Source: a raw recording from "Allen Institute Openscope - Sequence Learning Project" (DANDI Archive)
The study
Head-fixed mice passively watch three 2 s natural movie clips (A, B, C: greyscale close-ups of mice and their surroundings) while two-photon imaging covers four visual cortical areas at two depths each. Random-order sessions precede and follow training on A-B-C; the study asks whether neurons come to predict a learned sequence.

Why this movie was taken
One of many recordings in the collection, from a random-order session with no earlier training on record; the excerpt was not chosen for its content. Awake male mouse 683238, 99 days old, Cux2-CreERT2;Camk2a-tTA;Ai93 (GCaMP6f in upper-layer excitatory neurons, brighter when a cell fires); V1, 163 µm deep, 38 min into the session. Left: fluorescence, fixed contrast. Right: dF/F against each pixel's clip median, 0% black to +43% white, extra smoothing; flickering speckle is noise. Four raw frames averaged per frame, about 0.42 s apart, 0-59.32 s; 1.21 µm pixels; motion-corrected by the authors. Onsets (s): A -1.2, 0.8, 10.8, 16.8, 32.8, 34.8, 50.8, 58.8; B 6.8, 14.8, 20.8, 22.8, 24.8, 28.8, 36.8, 42.8, 44.8, 46.8, 48.8; C 12.8, 30.8, 54.8, 56.8; grey 2.8, 4.8, 8.8, 18.8, 26.8, 38.8, 40.8, 52.8. Running speed 0 throughout.

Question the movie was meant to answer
Which cells change brightness, when, and does this relate to the clips or grey screen?

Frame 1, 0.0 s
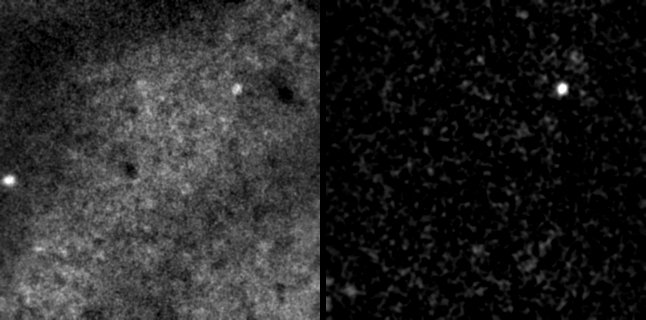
This is a patch of layer 2/3 in primary visual cortex of an awake, stationary mouse, where excitatory pyramidal neurons carry GCaMP6f. When such a neuron fires, calcium enters through voltage-gated channels and the sensor brightens within tens to hundreds of milliseconds, then fades over several hundred more, so brightness reports recent spiking with a lag. The diffuse mottled glow is mostly neuropil, the mesh of labelled dendrites and axons, while the dark gaps are probably blood vessels, which lack the sensor. In other work, layer 2/3 fires sparsely, held down by local inhibition, with each cell driven by particular features in its receptive field. Random clip order lets us ask which cells follow a clip's content before any sequence is learned.

Now, 1.2 s into clip A, the population is nearly silent. One compact, soma-sized spot stands far above its own median in dF/F, so that neuron has probably just fired, whether driven by A or spontaneously; later A presentations can test this. A second cell at the field's edge is brighter in raw fluorescence yet absent from dF/F, so it sits near its usual level: probably high resting calcium or sensor expression, or a filled nucleus in an unhealthy cell.

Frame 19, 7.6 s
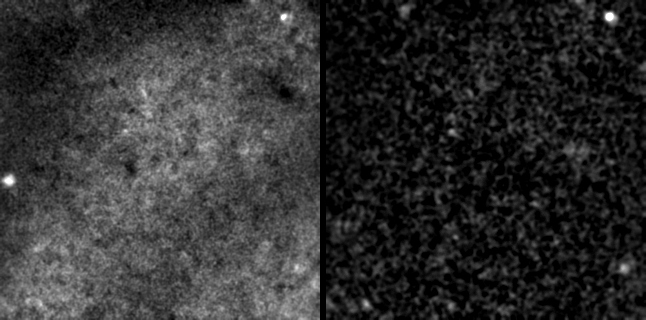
The neuron seen at the start probably follows a late part of clip A. It is quiet until 0.9 s into the next A, then bright from 1.3 s to the clip's end, having been bright 1.2 s into the first. Two presentations cannot exclude chance bursts, but this pattern favours a drive from particular clip content over one sustained through the clip. A different neuron, in the opposite corner, brightens strongly 0.5 s into A and has faded by 1.7 s, so different cells probably respond to different moments of the same clip.

With grey on, no soma stands out at 1 s. Just after the second grey starts, one soma flares alone, and near its end a cell beside the left vessel gap fires; with little to see on the screen, this is probably spontaneous or internally driven. Now, 0.8 s into B, a new cell near the upper edge is bright, with a dimmer one far from it, while the A cell stays quiet. The neuropil sank about 3% below its median in grey, recovered during the second grey, was still at its median 0.4 s into B and has now jumped almost 4%, so B may drive this last rise. The steady edge cell still shows no activity.

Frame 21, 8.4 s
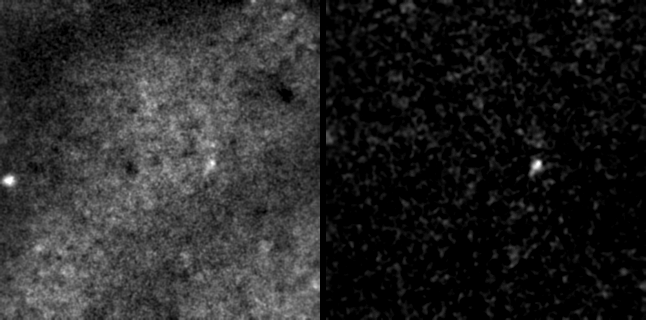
Activity passes from one set of neurons to another while clip B plays on, as expected if each cell fires only when its preferred feature crosses its receptive field. The upper-edge neuron, bright 0.8 s into B, falls to about half by 1.2 s and is nearly gone by 1.6 s. This fits a brief burst followed by calcium clearance and sensor decay. The dimmer cell below it holds to 1.2 s and fades by 1.6 s.

Meanwhile a neuron near the middle of the field, dark at 0.8 s, is bright by 1.2 s and remains so at 1.6 s, so it probably fired a larger burst or kept firing. Its signal tapers to one side, perhaps into a proximal dendrite carrying calcium from the same spikes.

The neuropil, almost 4% above its median at 0.8 and 1.2 s, is back at the median by 1.6 s although B continues. A rise tied to part of the clip would do this, as would a passing internal event. One presentation cannot separate drive from spontaneous firing; the B starting at 14.8 s offers a test.

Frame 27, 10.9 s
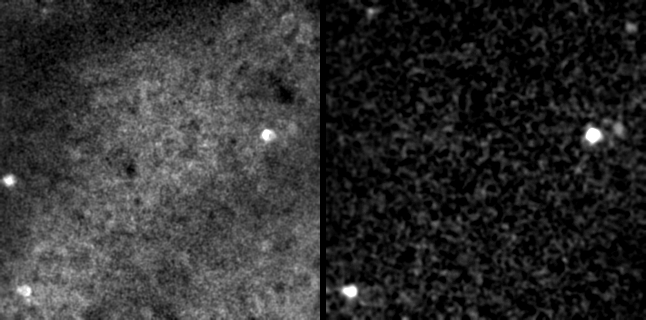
The local circuit falls quiet when grey replaces B, then becomes active again before A begins. The central neuron bright late in B is nearly gone by 8.8 s, as expected if its firing stopped and calcium was cleared. Through 9.7 s no soma stands out and the neuropil sits about 4% below its median, then recovers from 10.1 s with grey still on, so this slow rise looks internally generated.

At 10.5 s, about 1.7 s into grey, one neuron fires strongly. It stays bright at 10.9 s, so A cannot have started this burst; it is probably spontaneous, and the mouse is not running.

By 10.9 s a corner neuron has lit up, with dimmer spots elsewhere. It is the corner cell that fired early in the previous A. A is nominally only 0.1 s old, but each frame averages about 0.42 s, so a fast onset response is possible, as is the same spontaneous upswing. The A at 16.8 s can help separate them.

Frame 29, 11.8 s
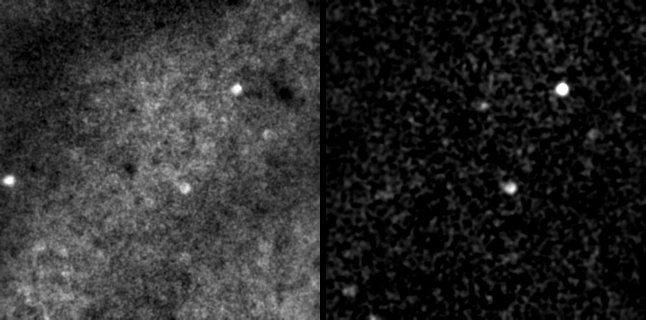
Activity again passes between neurons as clip A unfolds, so the circuit changes which cells fire rather than brightening as a whole. The neuron that burst during grey is weak by 11.4 s and fainter still at 11.8 s, as expected once spiking stops and calcium is cleared; A did not sustain it, which fits the spontaneous reading. The corner neuron stays bright 0.6 s into A, then falls to about a quarter of that by 1.0 s, so its firing probably stopped or slowed around 11.4 s.

The neuron beside the dark, probable vessel gap lights up by 0.6 s into A and is still strong at 1.0 s. It is the same cell that fired in both earlier A presentations, in the same place to within about a micrometre, and it has been silent in grey and B since its last A signal faded, so A probably drives it. Its onset is earlier than last time, when it was quiet until 0.9 s, so it is not tightly locked to one moment. By 1.0 s a central neuron has also joined, about 40 µm from the late-B cell, with a fainter cell above it. The neuropil slips from nearly 4% above its median to under 2%, consistent with sparse recruitment. The A at 16.8 s can test whether this order repeats.

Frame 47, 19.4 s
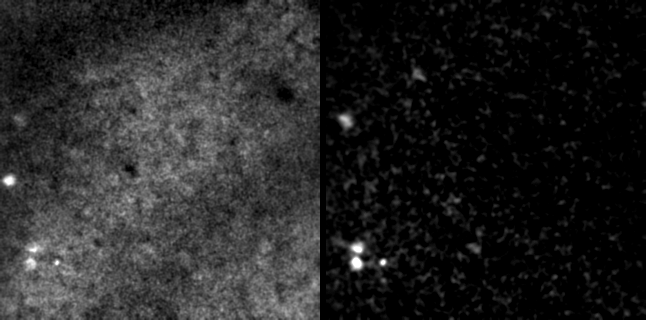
The neuron beside the dark vessel gap follows clip A again: it is silent through C and B, then active 1.3 s into the next A at under half its earlier strength. The central neuron that joined it last time returns weakly at 1.7 s, while the corner cell does not, so the A ensemble repeats in part, as expected if responses vary between trials. In C, a lower-central cell flickers at 0.7 s and a lower-left one fires strongly at 1.1 s. A left-central neuron fires 1.5 s into C and again 1.3 s into this A, so it may respond to features shared by both clips or fire spontaneously.

Clip B repeats its earlier order. At 0.8 s the same upper-edge and lower cells are bright, and from 1.2 to 1.6 s the same central neuron fires more strongly than before. This is the test set by the first B, and it favours clip drive over chance.

By 0.6 s into grey, these cells are quiet, and two close neighbours, a small spot (probably a process or the cap of a soma) and a separate cell have lit up. An offset response, late A drive or spontaneous firing could explain this. Neuropil dips only slightly, about 1%.

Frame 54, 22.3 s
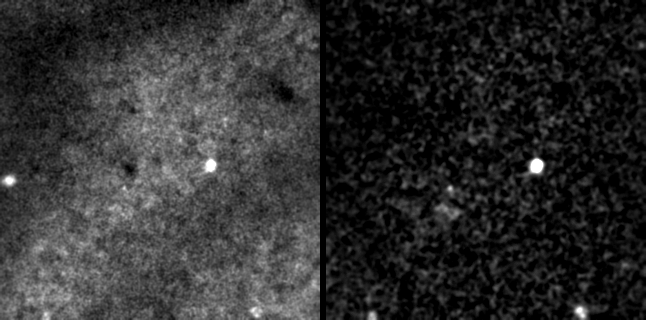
Clip B recruits the same short sequence of neurons for a third time. At 0.7 s into B, the upper-edge cell is dim while the one well below it is bright, the pair seen at this stage of both earlier Bs but with relative strengths reversed. Both fade as the central neuron lights up at 1.1 s and strengthens by 1.5 s, tapering slightly to one side. It sits within about a micrometre of the late-B neuron of the first two presentations, so it is almost certainly the same cell. Its growing signal implies spikes adding calcium faster than the cell clears it. Repeats after grey, C and grey favour drive by features at fixed moments in B.

The preceding grey was not silent. The two close neighbours faded from 1.0 s, and by 1.4 s two other cells fired strongly; by 1.8 s a pair beside the left vessel gap had joined them, one of which also fired at the end of an earlier grey. All were probably spontaneous and weak or gone by 0.7 s into B. The immediate repeat of B at 22.8 s can test the sequence.

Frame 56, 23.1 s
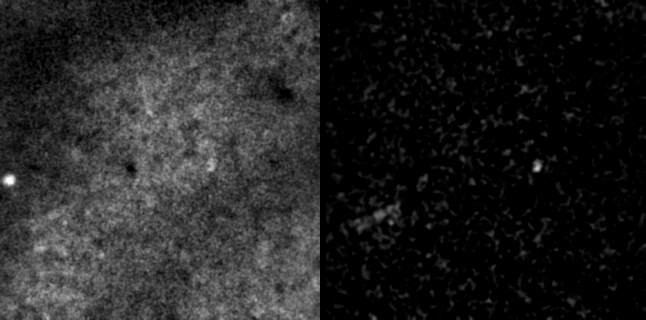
The late-B ensemble shuts down as clip B ends, and its restart has not yet recruited any clear soma. The central neuron, at its strongest 1.5 s into B, falls to about half by 1.9 s and is only a faint remnant 0.3 s into the repeat. This is what calcium extrusion and GCaMP6f decay would produce once a burst ends, so its firing probably stopped soon after 1.5 s. Two cells at the lower edge, also bright late in B, fade over the same interval.

Neuropil drops from about 3% above its median to nearly 2% below although no grey intervened. It had climbed through B, as it did in the first two Bs, so it probably follows the clip's own content rather than only the arrival of grey. The tissue texture holds, so a focus shift is a poorer explanation; internal state could contribute. One faint elongated patch at lower left rises against the trend, perhaps a process or local neuropil. The early-B pair is not yet evident, but at earlier Bs it was seen at 0.7-0.8 s.

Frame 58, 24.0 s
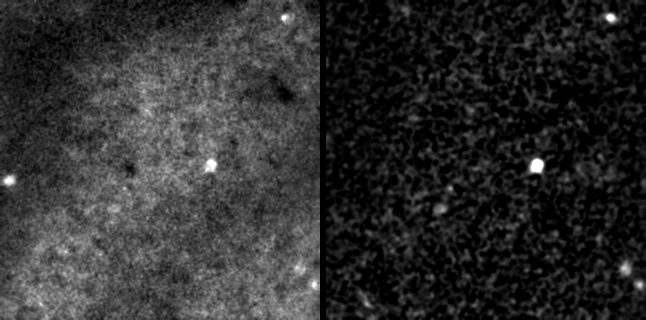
Clip B recruits the same ordered set of neurons on its immediate repeat, now the strongest evidence that B drives them. At 0.8 s into B, the upper-edge neuron and the one well below it are both bright. At 1.2 s the central neuron fires strongly, exceeding the dF/F display range, while the upper-edge cell dims slightly and the lower one clearly fades. The pair-then-centre order therefore recurs whether grey, C or B came before, and with no obvious fatigue in the central cell, although display saturation hides its exact size.

The central neuron's weak signal did not decline between 0.3 and 0.8 s, so what I called a remnant probably includes some low-rate firing. A cell beside the fading lower one brightens by 1.2 s, perhaps driven by slightly later content, and two small left-central spots, probably processes, flare at 0.8 s then weaken. Neuropil recovers to nearly 3% above its median while B plays, as it did by this point in all three earlier Bs, so renewed drive from B is the likeliest cause.

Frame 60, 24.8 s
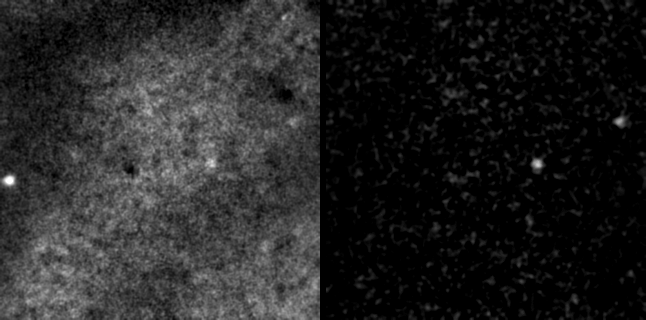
The central neuron's burst now ends at about the same point in clip B as before, so the clip probably sets both its start and its stop. It stays beyond the dF/F range at 1.6 s, then drops to a modest signal at 2.0 s, much as it did between 1.5 and 1.9 s of the previous B. The fall fits calcium clearance and sensor decay after spiking stops, though saturation hides when it began. The upper-edge neuron is only faint at 1.6 s, and the lower cell and its neighbour are already gone, so their activity was briefer.

Neuropil dims widely by 1.6 s, as it did toward the end of the earlier Bs here. With no grey in between, this favours a drop in drive from late-B content.

A neuron just below the upper vessel gap brightens just as the third B starts, too early for that repeat to drive it unless its response is very fast. It lies about 80 µm from the A-responsive cell, so it is a different one. Late-B drive or spontaneous firing is likelier.

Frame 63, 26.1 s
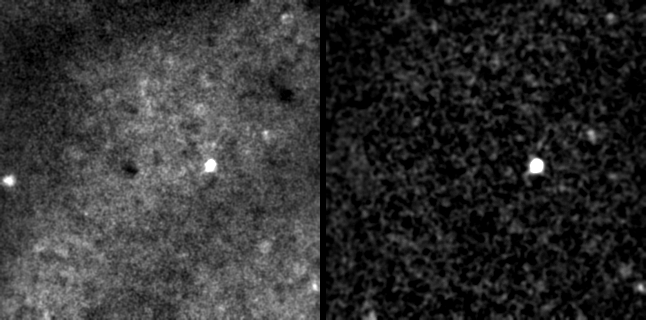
Clip B drives the same ordered firing a third time in a row, and the central neuron now shows a cleaner onset. Its leftover signal from the previous B fades steadily to a weak trace by 0.9 s, as expected from calcium clearance with little new spiking, then exceeds the dF/F range at 1.3 s. So it probably starts firing strongly around 1 s into B; the low-rate early firing I suggested last time is not a consistent feature.

The upper-edge neuron is faint at 0.4 s, bright at 0.9 s and much weaker by 1.3 s, a brief burst before the central cell's. Its lower partner responds only weakly, though the neighbour again brightens by 1.3 s, so timing repeats better than amplitude. A small spot above and beside the central neuron also appears, at the place of the neuron that burst in grey at 10.5 s, so that cell probably fired a little here too.

The neuron below the upper vessel gap is silent by 0.4 s, so this B did not sustain it. Neuropil is again low early and recovers by 0.9 s; this recurrence favours clip-locked drive.

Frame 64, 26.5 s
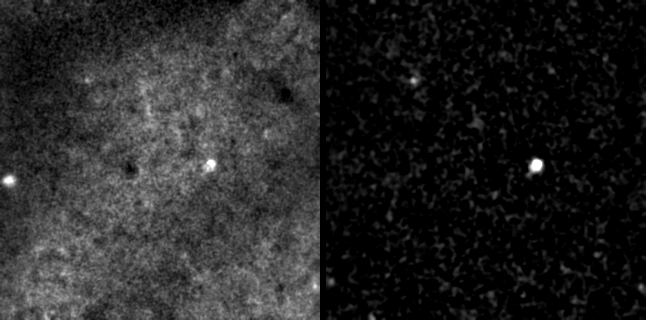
The central neuron is probably past the peak of its burst, with clip B still playing at 1.7 s. It remains beyond the dF/F range, but in raw fluorescence its bright area has shrunk and dimmed, so calcium is probably now leaving faster than new spikes bring it in. Its side extension persists on the same flank, supporting a proximal dendrite that shares the somatic calcium rise. Because grey follows at 26.8 s instead of another B, the coming decay can test whether the burst's end depends on what comes next.

The upper-edge neuron, the lower cell's neighbour and the small spot beside the central neuron have fallen close to background, so their briefer responses are over or ending. A small upper-left spot, perhaps a process or the cap of a soma, brightens now; one appearance cannot tie it to B.

Neuropil dims widely again, from almost 4% above its median to just below it, the third B in a row in which it falls late. That favours a clip-locked loss of drive; the tissue texture holds, so a focus shift is less likely.

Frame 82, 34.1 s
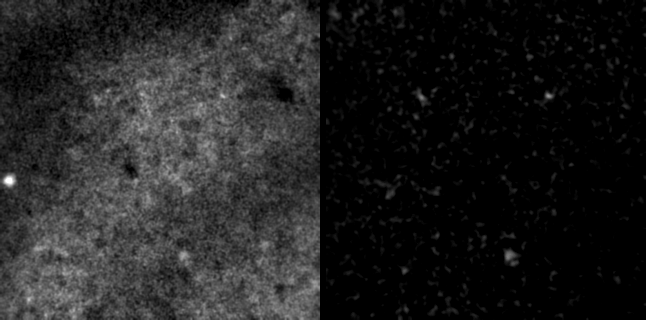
Clip B drives its sequence once more, and the burst ends whatever follows. The central cell has no clear signal 1.0 s into grey and stays quiet 0.2 s into the next B. The edge pair then leads at 0.6 s, the central cell exceeds the dF/F range at 1.5 s, and it is at background from 0.3 s into C. This favours late-B content setting its firing, with calcium clearance and sensor decay erasing the signal afterwards.

During grey, a neuron below the upper vessel gap fires strongly and another more weakly, probably spontaneously. The strong one overlaps the cell that burst in grey at 10.5 s, now with a second bright part beside it, perhaps a touching neighbour.

Clip C also repeats: a lower-central neuron lights up at 0.8 s, then a lower-left and an upper-left one at 1.2 s, the order seen in the first C. The lower-central cell returns more weakly now, 1.3 s into A, so it is not exclusive to C. The A-linked cell by the vessel gap gave only a weak response 0.4-0.9 s into this A, about a fifth of its best.

Neuropil was raised 1.1 to 1.5 s into B and fell by 1.9 s, slightly later than before. It is widely low now, during A.

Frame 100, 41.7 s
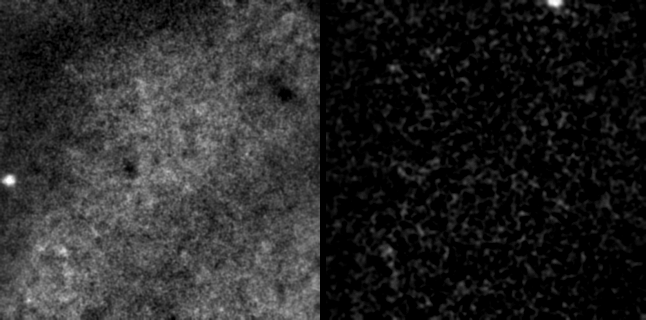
Clip B again engages its ensemble, while A drives the circuit weakly. At 0.5 s into A no soma stands out, so the corner neuron active early in two earlier presentations failed again. By 1.4 s the A neuron about 40 µm from the late-B cell fires moderately, as it did late in several earlier As, and the vessel-gap A cell only faintly. By 1.8 s only a weak, elongated patch beside the upper vessel gap has risen.

In B the upper-edge neuron leads at 0.6-1.1 s, its lower partner only weakly. At 1.1 s the late-B central cell fires strongly and peaks at 1.5 s, now responding after A too. A small cell in the lower corner fires with it. By 0.3 s into grey the corner cells are gone and the central one is a faint remnant, consistent with bursts followed by calcium clearance and sensor decay.

The neuropil, only slightly raised in this B, collapses to 4% below its median, then recovers while grey continues, as in the first grey, so internal activity probably contributes. At 2.9 s of continuous grey, a cell at the upper border fires, probably spontaneously. It lies about 70 µm from the early-B neuron, so it is a different cell.

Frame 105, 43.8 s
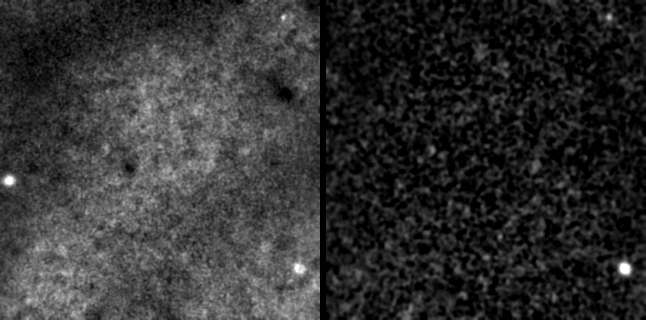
Firing passes from a spontaneous group late in grey to different cells as clip B begins. With grey still on, two close neighbours beside the left vessel gap light up, the right-hand one first, then a cell at the lower border. The same pair fired together late in an earlier grey, at 20.6 s, so they may share an internal drive or be connected. Both have faded 0.1 s into B, too early for B to have silenced them. The lower-border cell peaks then and is weak by 0.5 s.

The lower neuron of the early-B pair begins to brighten 0.5 s into B and exceeds the dF/F range by 1.0 s, so its calcium is still building. The upper-edge neuron accompanies it weakly, at about a third of its best, so the pair responds again with relative strengths shifted.

The upper-border cell fires in two pulses in late grey and fades through early B; it is separate from the early-B neuron. The late-B central cell shows only a weak signal at 0.5-1.0 s, as its usual onset after about 1 s predicts. Neuropil has already risen to nearly 4% above its median.

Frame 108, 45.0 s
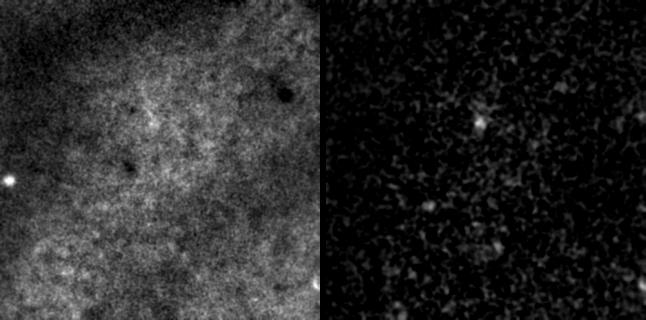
Clip B again passes firing from one neuron to the next. The lower cell of the early-B pair, beyond the dF/F range at 1.0 s, is only weak by 1.4 s and gone by 1.8 s, so its burst was brief and calcium clearance and sensor decay removed the signal. As it fades, the late-B central cell, barely above background at 1.0 s, goes beyond the range at 1.4 s. It is in the same place to within about a micrometre, so B drives it after grey too. It falls to a modest signal by 1.8 s and is almost gone 0.2 s into the next B, matching its earlier shutdown.

A third group lights up at 1.8 s: a lower-left soma and an elongated upper-central pair of spots, perhaps a soma with its process. The elongated patch also rose at the end of the B at 28.8 s, so late-B content may drive it. It lingers into the repeat while the soma disappears. A cell at the lower-right border then appears, probably too early for the new B to drive it.

Neuropil, about 4% above its median through most of B, has returned almost to the median 0.2 s into the repeat, the fall now familiar at the end of this clip.

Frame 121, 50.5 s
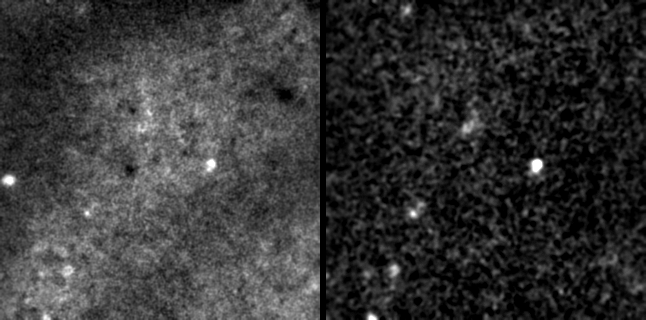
Clip B keeps engaging the circuit in order, but for two presentations the response is weak. In the B at 44.8 s the early pair fires at 0.6-1.1 s, yet the central neuron barely rises at any moment, at about a tenth of its usual signal, and the neuropil hardly lifts. In the next B the pair is weak and the central neuron reaches only about a quarter, although the lower cell's border neighbour is strong at 1.2 s. In the third the pair is strong at 0.8 s and the central neuron again exceeds the dF/F range from 1.3 s. Recovery came without any pause in B, so simple fatigue is a poor explanation; a change in gaze, arousal or gain is likelier. In other work, V1 responses to natural movies occur at stable times with unstable gain across weeks [PMC8397750].

A lower-left soma and an elongated upper-central patch, perhaps including a process, again brighten late in B, joined by small spots nearby and two border cells. Neuropil fell by the end of the two weak Bs but is still nearly 5% above its median at 1.7 s, so its late fall can be delayed.

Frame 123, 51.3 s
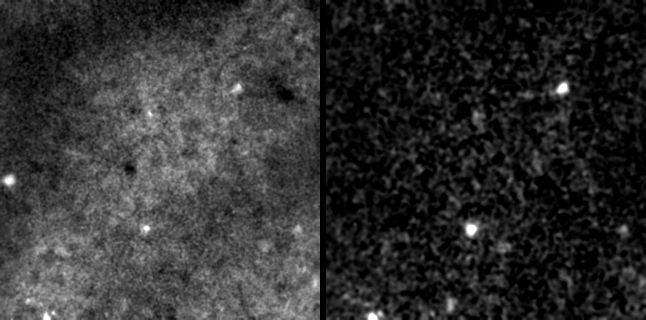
As clip B gives way to A, the late-B group shuts down and a new pair of neurons takes over. The central neuron, beyond the dF/F range 1.7 s into B, is modest 0.1 s into A and nearly gone by 0.5 s. It therefore switches off before A as it did before grey and another B, with calcium clearance and sensor decay removing the signal. The lower-left soma and the small spots near it fade too, while a lower-border cell stays bright across the transition, so A did not start its firing.

By 0.5 s into A, a neuron beside the upper vessel gap and a lower-central one both exceed the range, though neither stood out 0.1 s into A. That leaves time for visual drive. The vessel-gap cell is in the same place as the one active in every earlier A, strongly in three, at under half strength in the one at 16.8 s and faintly in the two before this, and never clearly in B, C or grey except as a fading A signal. That makes A its likely driver, with variable strength. Neuropil does not surge with them, so recruitment stays sparse.

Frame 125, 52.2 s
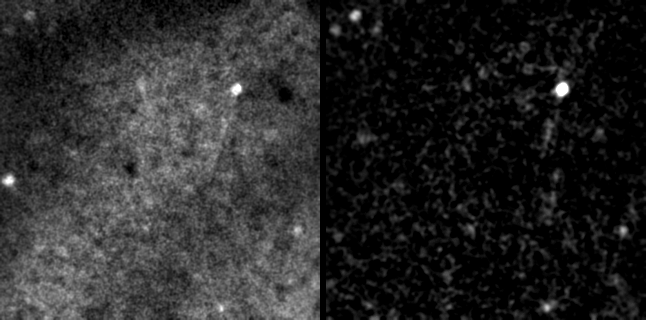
Clip A holds the neuron beside the upper vessel gap in prolonged firing while briefer responses pass around it. That cell stays beyond the dF/F range from 0.5 to 1.4 s into A and becomes clearly brighter in raw fluorescence by 1.4 s, so spikes are probably still adding calcium faster than it is cleared. It has now responded in every A so far, though weakly in some. A faint, patchy line running away from the soma also appears. Part of it, about 45 µm from the soma, also brightened 1.3-1.4 s into two earlier As, but not while the soma was already bright 0.5-0.9 s into this one. It may therefore be another neuron's process driven by the same moment of A, rather than this cell's own dendrite.

The lower-central neuron fades from 0.5 s and is weak by 1.4 s. It lies over 50 µm from the lower-central cell seen in C, so it is a separate neuron. A lower-right cell peaks near 0.9 s, then weakens, while the lower-border cell disappears. An upper-left corner soma and fainter neighbours join by 1.4 s, driven by later content or spontaneous.

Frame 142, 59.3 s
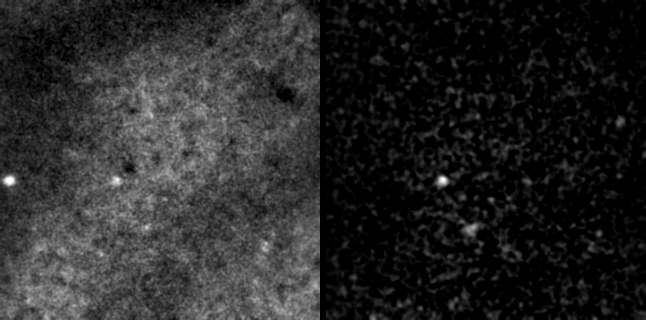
The circuit empties during grey, then clip C brings its own neurons back twice. The A-linked cell by the upper vessel gap fades to a weak trace 0.6 s into grey as calcium is cleared. A different neuron just above the gap fires then, an offset response or spontaneous burst. By 1.9 s into grey no soma stands out and neuropil is about 1% low; it recovers slightly 0.7 s into C.

In both Cs a lower-central neuron brightens at about 0.7-0.8 s, and a lower-left one goes beyond the dF/F range at 1.2-1.3 s, with a small upper-left cell at the same time. The same three fired in this order in the two earlier Cs, so four of four presentations now tie them to C. Only the lower-central cell has fired clearly elsewhere, once in A. Timing repeats better than strength: the lower-left signal is largest in this last C.

Now, 0.5 s into A, both are quiet and a neuron beside the left vessel gap has fired. The other lower-central cell that fired at this moment of the previous A returns, more weakly. The upper vessel-gap cell is absent, but it was also silent at 0.5 s in two earlier As and fired by 1.3 s, so the clip stops too soon to call this a failure.

